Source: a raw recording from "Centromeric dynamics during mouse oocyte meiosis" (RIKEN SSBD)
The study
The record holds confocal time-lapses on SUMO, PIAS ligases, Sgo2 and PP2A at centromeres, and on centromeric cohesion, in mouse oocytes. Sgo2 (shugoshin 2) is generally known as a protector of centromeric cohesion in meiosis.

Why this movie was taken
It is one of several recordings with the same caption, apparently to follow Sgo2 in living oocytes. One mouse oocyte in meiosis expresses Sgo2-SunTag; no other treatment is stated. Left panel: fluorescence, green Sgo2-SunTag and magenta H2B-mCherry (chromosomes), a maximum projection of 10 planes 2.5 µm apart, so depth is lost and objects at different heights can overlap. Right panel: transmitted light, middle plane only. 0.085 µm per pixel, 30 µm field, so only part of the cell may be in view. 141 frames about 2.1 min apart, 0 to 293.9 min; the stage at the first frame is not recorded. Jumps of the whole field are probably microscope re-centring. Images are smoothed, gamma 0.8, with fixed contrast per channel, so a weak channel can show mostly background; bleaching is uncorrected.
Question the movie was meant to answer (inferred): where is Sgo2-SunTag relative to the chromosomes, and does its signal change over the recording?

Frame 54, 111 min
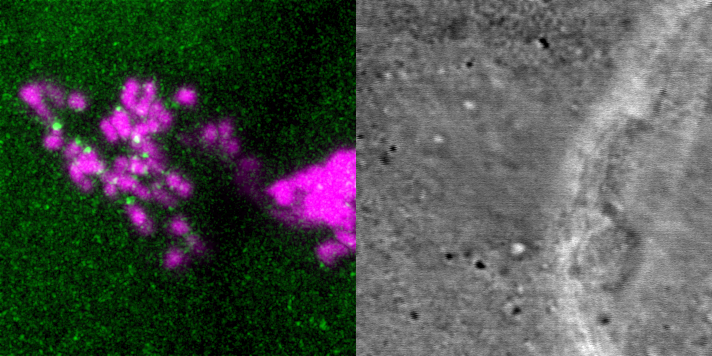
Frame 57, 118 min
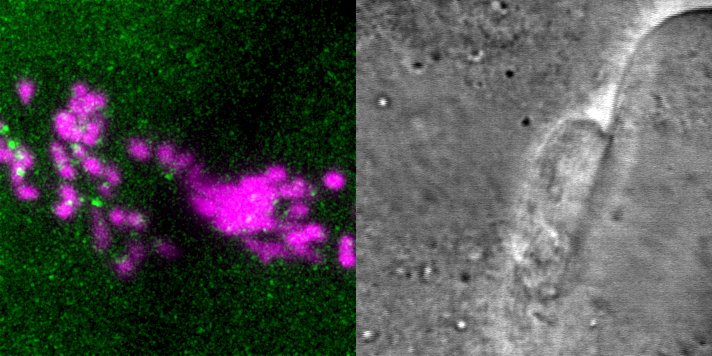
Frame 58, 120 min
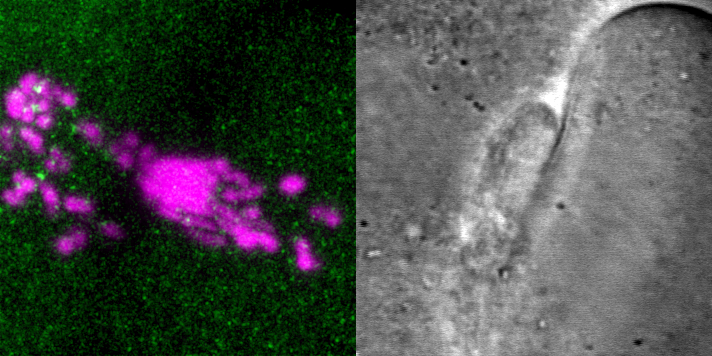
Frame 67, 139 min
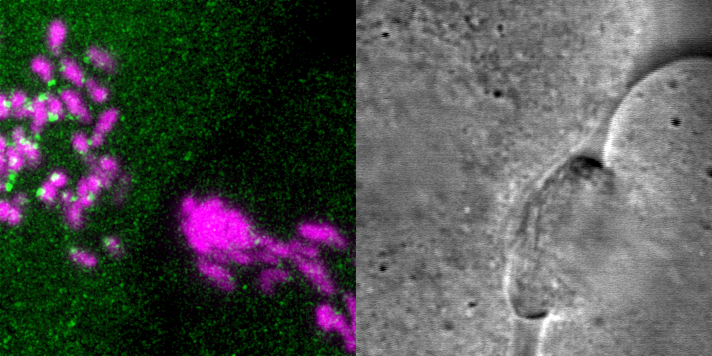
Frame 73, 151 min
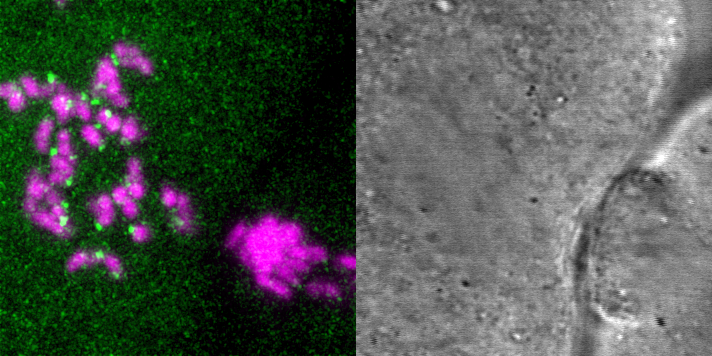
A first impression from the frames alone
Polar-body chromosomes individualise like the oocyte's but mostly fail to regain Sgo2 foci. Seen: bodies split from the polar-body mass from about 118 min, soon after the oocyte set scatters, yet well-separated thin rods there at 185 to 235 min carry no lasting foci. Single foci occur at 126 and 132 min. Dense chromatin cannot hide foci on isolated rods. Inference: individualisation and Sgo2 recruitment appear uncoupled, with a shared early cue for the first but insufficient reporter, kinase activity or kinetochore assembly for the second. Another oocyte in the series has clear polar-body foci, so this is variable and not a rule.

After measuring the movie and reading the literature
Polar-body chromosomes regain Sgo2 weakly, not never
After the first meiotic division, chromosomes in the small discarded cell (the polar body) carried the protector protein Sgo2 again in all three recordings where it could be measured, but more weakly than the egg's chromosomes, and in one of the three the signal then fell below what can be detected.

First, the limits. No test here reaches cause: endogenous Sgo2, kinases and raw stacks are unavailable, and the implant test shows that foci scaled to the polar body's lower reporter level would mostly be missed (17-34% found at 0.35 strength).

After anaphase I, Sgo2 leaves mouse oocyte chromosomes and returns towards metaphase II (PMC12436617). The first reader saw polar-body chromosomes separate but mostly lack Sgo2 foci, and inferred that separation and recruitment are uncoupled.

The late observation holds in this oocyte: on separated polar-body rods at frames 93-125, peaks are no more frequent than in cytoplasm (0.11-0.19 against 0.15-0.19), while oocyte rods score 0.57-0.65 at frames 93-110. 'Fail to regain' does not hold. Averaged over chromatin, the polar body shows a weak excess of 10.1+-1.3 (oocyte 48) at frames 66-72, falling to -0.4+-0.6 (oocyte 25) at 101-110. Shifted masks give -2.0 at frames 61-72, and foci density agrees.

Several measurements are less favourable. Per-rod scoring supports recruitment only at frames 61-65. The oocyte's signal also halves by frames 101-110. Polar-body excess shows one marginal rise at frames 131-135 (5.4+-1.2, null 2.1), so final loss is not certain.

In the other movies, L4's polar body keeps foci above its cytoplasm to the end (56-87 against 0-18 per 1000 um2). L2's polar body, identified at extrusion, gains signal while its bodies separate, reaches 53 (oocyte 67) in one frame, then stays near 20 (oocyte 46-62). Regain is 3 of 3 measurable oocytes, weaker than the egg 3 of 3, complete loss 1 of 3. L11 is too brief to count.

Uncoupling is therefore not supported: recruitment accompanies separation in L24 and L2. Less reporter would explain L4, but not L2, where diffuse levels are nearly equal. A further polar-body factor is inferred. L24 may be a poor cell: about 40 bodies are counted in the egg.

Processing could contribute. Maximum projection loses depth and raises noise peaks; about a quarter of late polar-body ring pixels are clipped to zero, which makes linear ratios uncertain; bleaching is uncorrected. Comparison within the same frames limits but does not remove these.

The record is silent, the probable source paper was not readable, and searches found no report on polar-body Sgo2. What remains is modest: weaker Sgo2 reloading in the polar body, in three cells with an overexpressed reporter.

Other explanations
1. Detection limit or reporter dilution only (about 25%). For: implants at 0.35 strength are found 17-34% of the time; 23-26% of ring pixels in the late PB are clipped to zero, so the diffuse ratio and the linear scale there are unreliable. Against: at frames 101-110 scaling the oocyte's 25 by about 0.36 predicts about 9, and -0.4+-0.6 is measured; L2.
2. Individualisation uncoupled from Sgo2 recruitment, as first proposed (about 10%). For: rods stay separate after the signal is lost in L24. Against: signal is present while bodies separate in L24 and L2, and persists in L4. Onset was not seen in L24 (PB out of view before frame 54) or L4.
3. L24 abnormal (can coexist). About 40 H2B maxima on the oocyte side at frames 72-75, where 20 dyads are expected, suggest separated chromatids; a dyad can also give two maxima. The only case of complete loss may therefore be a poor cell.
4. Projection, focus or bleaching (about 5% as sole cause). H2B in the PB is bright, and oocyte foci persist in the same frames to about frame 110, but depth was not available.

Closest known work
Nearest, opened in passages: PMC12436617. Same: most endogenous Sgo2 leaves the pericentromere at meiosis I exit and is recruited again at high levels towards metaphase II. Differs: oocyte; no PB measurement in the passages read. Left as new: weaker reloading on PB chromosomes, in three cells with an overexpressed reporter.
PMC8629431 (opened in passages): SGOL2 accumulates in pericentric chromatin in meiosis II; MI or MII behaviour is carried by the chromosomes and not the cytoplasm, which would allow MII-like PB chromosomes. PB Sgo2 not seen there.
PMC5612927 (abstract only): Bub1 and Mps1 kinase activities needed for Sgo2 at centromeres in meiosis I.
PMC8013787 (opened in passages): mNeonGreen-Sgol2 construct in mouse oocytes; polar bodies used to select eggs.
PMC9194678 (opened in passages): SUMO and PML; no PB Sgo2 found.
Searches on PB chromosomes returned nothing matching.

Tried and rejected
Threshold of 30 grey levels: rejected, cytoplasmic noise peaks are as frequent as PB peaks. Per-rod focus fraction alone: low power for weak foci, so averaged excess and a shifted-mask null were added. L2 frames 74-94: sets touch, not used. L24 frames 126-141: PB bunched; measured and reported but inconclusive. L11: too few PB bodies. PB identity in L2 comes from the extrusion frames, after which the tracker stays on the PB.

